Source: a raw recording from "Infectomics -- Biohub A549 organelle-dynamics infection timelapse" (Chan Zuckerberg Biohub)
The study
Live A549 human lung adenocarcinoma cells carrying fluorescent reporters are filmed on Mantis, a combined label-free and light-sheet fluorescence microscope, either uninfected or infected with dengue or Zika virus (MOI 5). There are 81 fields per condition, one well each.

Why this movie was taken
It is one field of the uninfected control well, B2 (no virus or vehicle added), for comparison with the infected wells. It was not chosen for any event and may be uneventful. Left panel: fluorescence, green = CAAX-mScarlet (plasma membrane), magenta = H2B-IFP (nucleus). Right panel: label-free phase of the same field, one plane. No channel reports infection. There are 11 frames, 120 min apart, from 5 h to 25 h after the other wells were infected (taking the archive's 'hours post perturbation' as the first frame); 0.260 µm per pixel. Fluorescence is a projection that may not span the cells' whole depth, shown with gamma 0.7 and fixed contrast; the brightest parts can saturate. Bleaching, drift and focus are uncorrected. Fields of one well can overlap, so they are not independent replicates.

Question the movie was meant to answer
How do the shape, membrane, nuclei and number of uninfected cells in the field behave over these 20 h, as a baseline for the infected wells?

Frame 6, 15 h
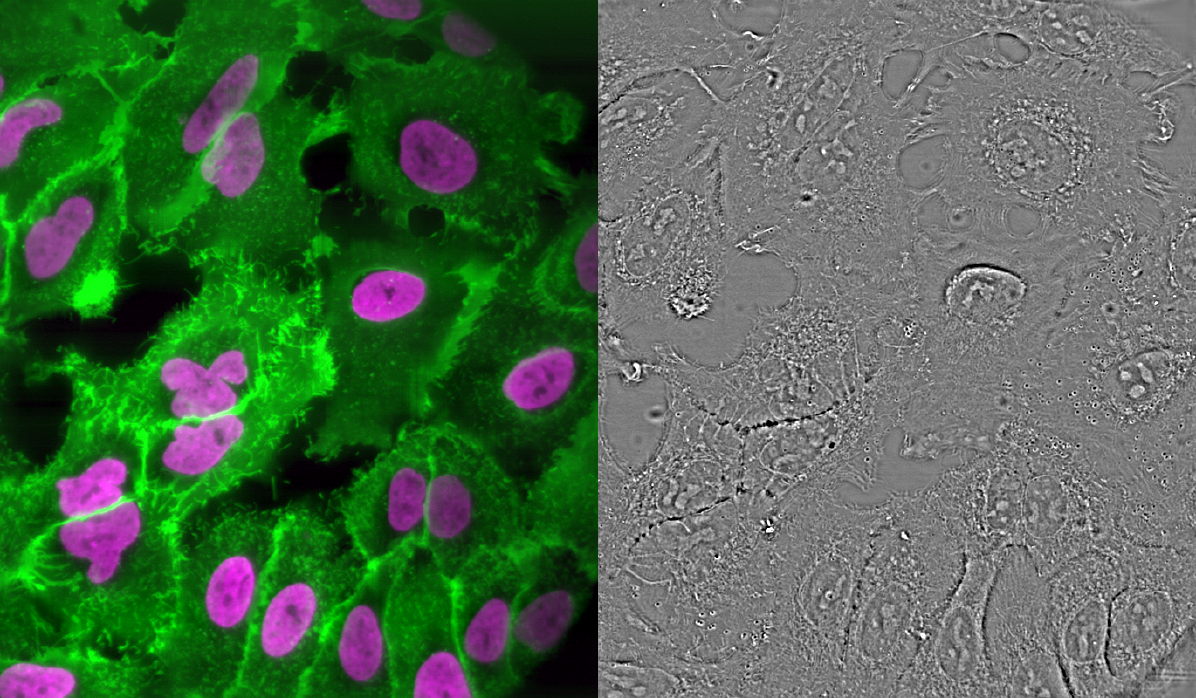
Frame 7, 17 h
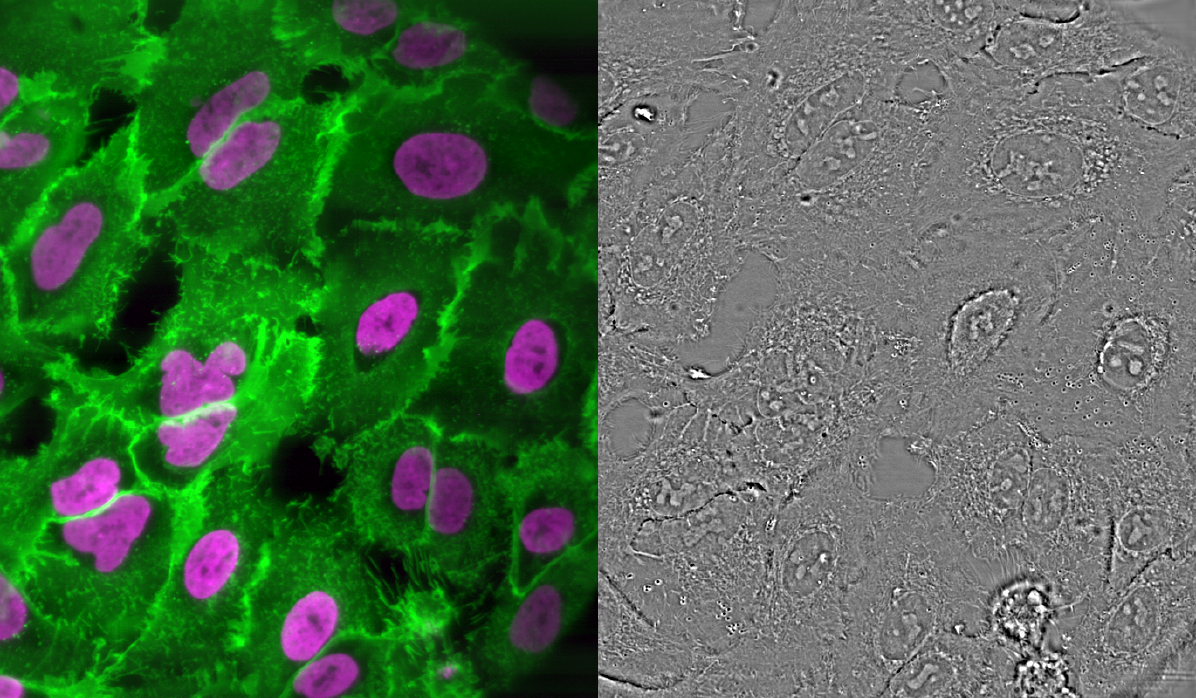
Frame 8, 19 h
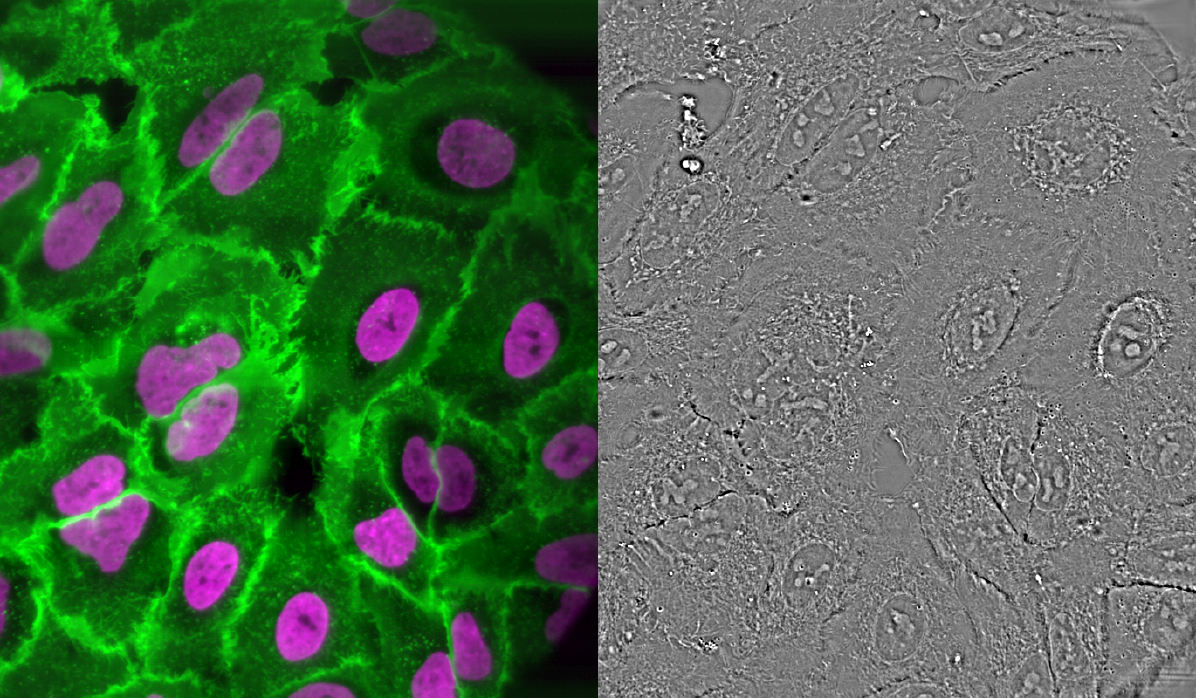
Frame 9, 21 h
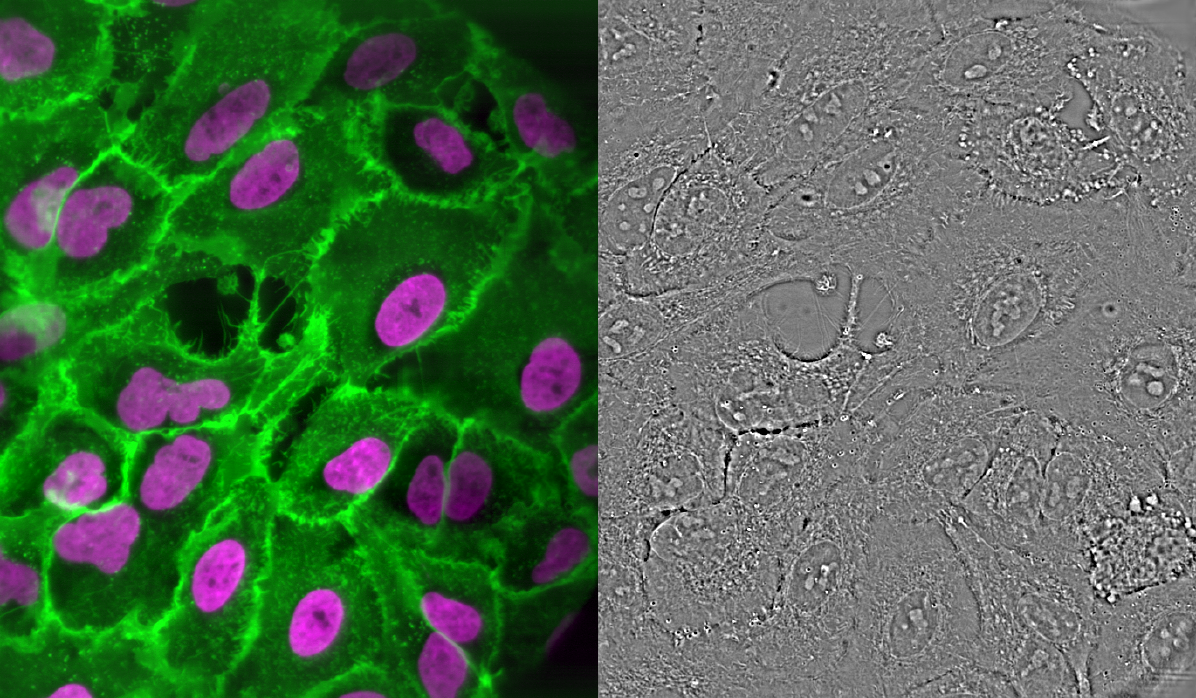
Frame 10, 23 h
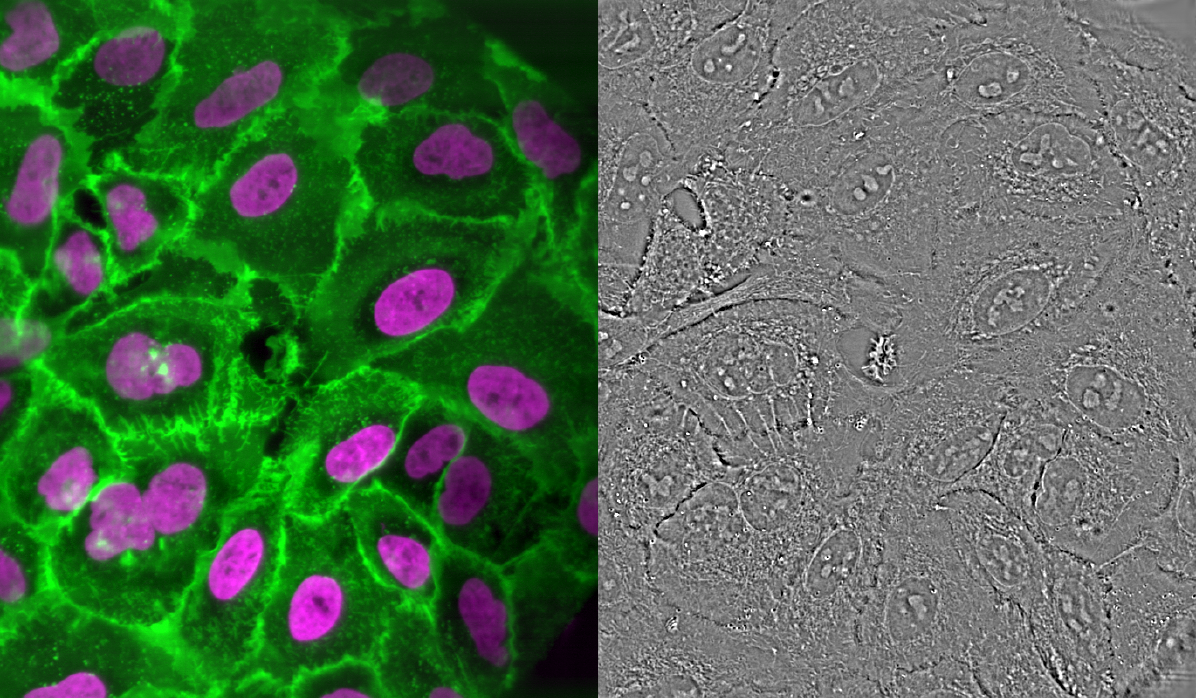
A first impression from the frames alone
Nuclei of neighbouring cells sit face to face against a shared border, and some pairs later let go. Seen: at 15-19 h four pairs of nuclei lie flush on either side of a bright CAAX line, often with matching flattened faces, although each cell has ample cytoplasm elsewhere. In the cluster's upper pair the nuclei were farther apart at 13 h and converged, so this is not only leftover closeness after division. The pair above the centre stays paired from 7 to 19 h, then its nuclei move apart from 21 to 25 h. Known: nuclei are usually positioned toward the cell centre by microtubule and actin forces, and sisters start adjacent. Inference: a junction, midbody remnant or polarised cytoskeleton may hold or draw nuclei to particular contacts, then release them.

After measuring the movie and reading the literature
Neighbouring cells' nuclei meet at their shared border
In sheets of cultured lung cancer cells, the nuclei of some touching cells lie side by side against their common border for hours; of seven such pairs followed, three are recent sisters that stayed close and three moved together while both nuclei were between divisions (two of these from well apart), but whether anything draws or holds them there was not tested.

The cause of this arrangement is untested: the movies carry no centrosome, midbody or junction marker, no depth information and no perturbation. What follows is about position.

After a cell divides and its daughters spread, each nucleus would be expected to drift back towards the middle of its cell. In this uninfected A549 field several do not. At 15-17 h, 4 of 4 named pairs of nuclei touch a thin CAAX-bright border from both sides, with centroids 11-15 µm apart, while the cells have room on the far side.

Their histories differ. The lower pair was in anaphase at 5 h and touched from 9 to 21 h. The pair above the centre was one nucleus at 5 h and two at 7 h; it stayed within 15 µm until 19 h, then separated to 31 µm by 25 h. Closeness left over from division is enough to explain these. The upper lobed pair was 18 µm apart at 11-13 h, 13 µm at 17 h and 20 µm at 21 h, but it was also close at 5 h, so this is a return, and its kinship is unknown. The fourth pair never clearly parted.

Other movies give three more pairs. In a second field of the same well, two nuclei 27 µm apart at 11 h touch from 15 h to 25 h, with no division seen in either cell at 2 h sampling. In a dengue-well field a pair closes from 22 to 15.5 µm, touches in two frames and opens to 23 µm. A Zika-well pair is inferred to be sisters. So 3 of 7 pairs are sisters, 3 converged in interphase and 1 is unknown; uninfected cells show it.

Several results speak against a special attraction. Pairs at every distance moved apart on average; only 1-2% of those beyond 21 µm came close in one frame. Nuclei were no more off-centre than random placement overall. Flush pairs exceeded chance clearly only in the main movie (7 against 1.9; elsewhere 7 against 3.8), with poor cell outlines and repeated pairs, and the best example was outside that test. Some daughters were apart one frame after division. In favour, close pairs change distance less per 2 h (1.1 against 3.4 µm), partly inflated by lobed nuclei.

Projection could fake flush contact, and my splitting along the CAAX line imposes touching masks; neither can create centroid movements of 13-17 µm.

My reading: persistent sister closeness, plus rare interphase meetings at a border that may be chance. The record is silent. The nearest opened paper reports sisters remaining neighbours; interphase convergence on a shared border was not found, but cadherin work I recall could not be opened.

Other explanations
Leftover closeness after division: explains A, D and the Zika pair; does not alone explain the approach of the 002002 pair, the dengue pair or B, although these could be older sisters that parted and returned.
Chance meeting in cells of this shape: not excluded, about 50% for the convergent pairs. Random re-placement gave 1.9 expected against 7 seen flush pairs in the main movie (27 neighbour-pair frames), and 3.8 against 7 in the other four (178 pair-frames): 002002 0.0 against 0, Zika 0.5 against 1, dengue 1.1 against 3, 005005 2.2 against 3. The excess outside the main movie is small; the same pairs recur, cell outlines were partly wrong (A's lower cell far too small), one of the seven main hits is of doubtful identity and edge cells were dropped.
Projection overlap: CAAX haze over some nuclei shows that cells overlap in depth. Nuclei mostly lie beside a thin line rather than over each other, but flush contact in 3D is unproven. Projection cannot make centroids move 13-17 µm together or apart.
Crowding: disfavoured in the main movie, where pairs appear beside open gaps; not measured elsewhere.
Midbody remnant or other tether: not testable with these markers.
Infection: not required, since uninfected fields of B2 show it.

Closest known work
Nearest paper opened: PMC5702049: in intestinal organoids 70% of mitotic sisters remain neighbours and 30% separate after division. Same: sisters often stay adjacent. Different: columnar organoid cells; nuclei used as a proxy for cell position; no flattening of nuclei at a border and no later convergence in the passages read. This covers route 1; what is left is interphase nuclei converging on a shared border (3 pairs here).
PMC11450824 (opened): in Drosophila germband, tightly packed nuclei deform and disperse. Same: nuclei of neighbouring cells constrain and deform. Different: crowded embryo epithelium with nuclei dispersing; here spread cells with spare room.
PMC6221937 (not opened, abstract): muscle nuclei specialised near cell-cell junctions; different cell type.
Leads recalled from memory, not tested: work by Dupin and colleagues and by Desai and colleagues (2009) on cadherin contacts setting nuclear off-centring and centrosome position. A guessed id for the former was not in the open collection, and searches returned neither. If as I recall, they make nuclei shifting towards contacts a known kind of behaviour, leaving only the face-to-face meeting in two neighbours.

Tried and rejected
Fully automatic nuclear segmentation split lobed nuclei and merged flush pairs, so pairs were re-measured with hand seeds. The random-placement null is kept only as weak evidence. Nuclear off-centring as a general property: mean offset from the cell centroid was above random placement in 9 of 20 frames (all 4 main-movie frames), equal in 2 and below in 9, so not general. Net attraction: mean distance rose in every class. An apparent loss of border between the B-lower and C-lower cells at 23-25 h was not pursued; fusion and overlap cannot be told apart. Movies 005007, 007005 and 000002 were never opened; 005005 and 004000 were not tracked by hand.

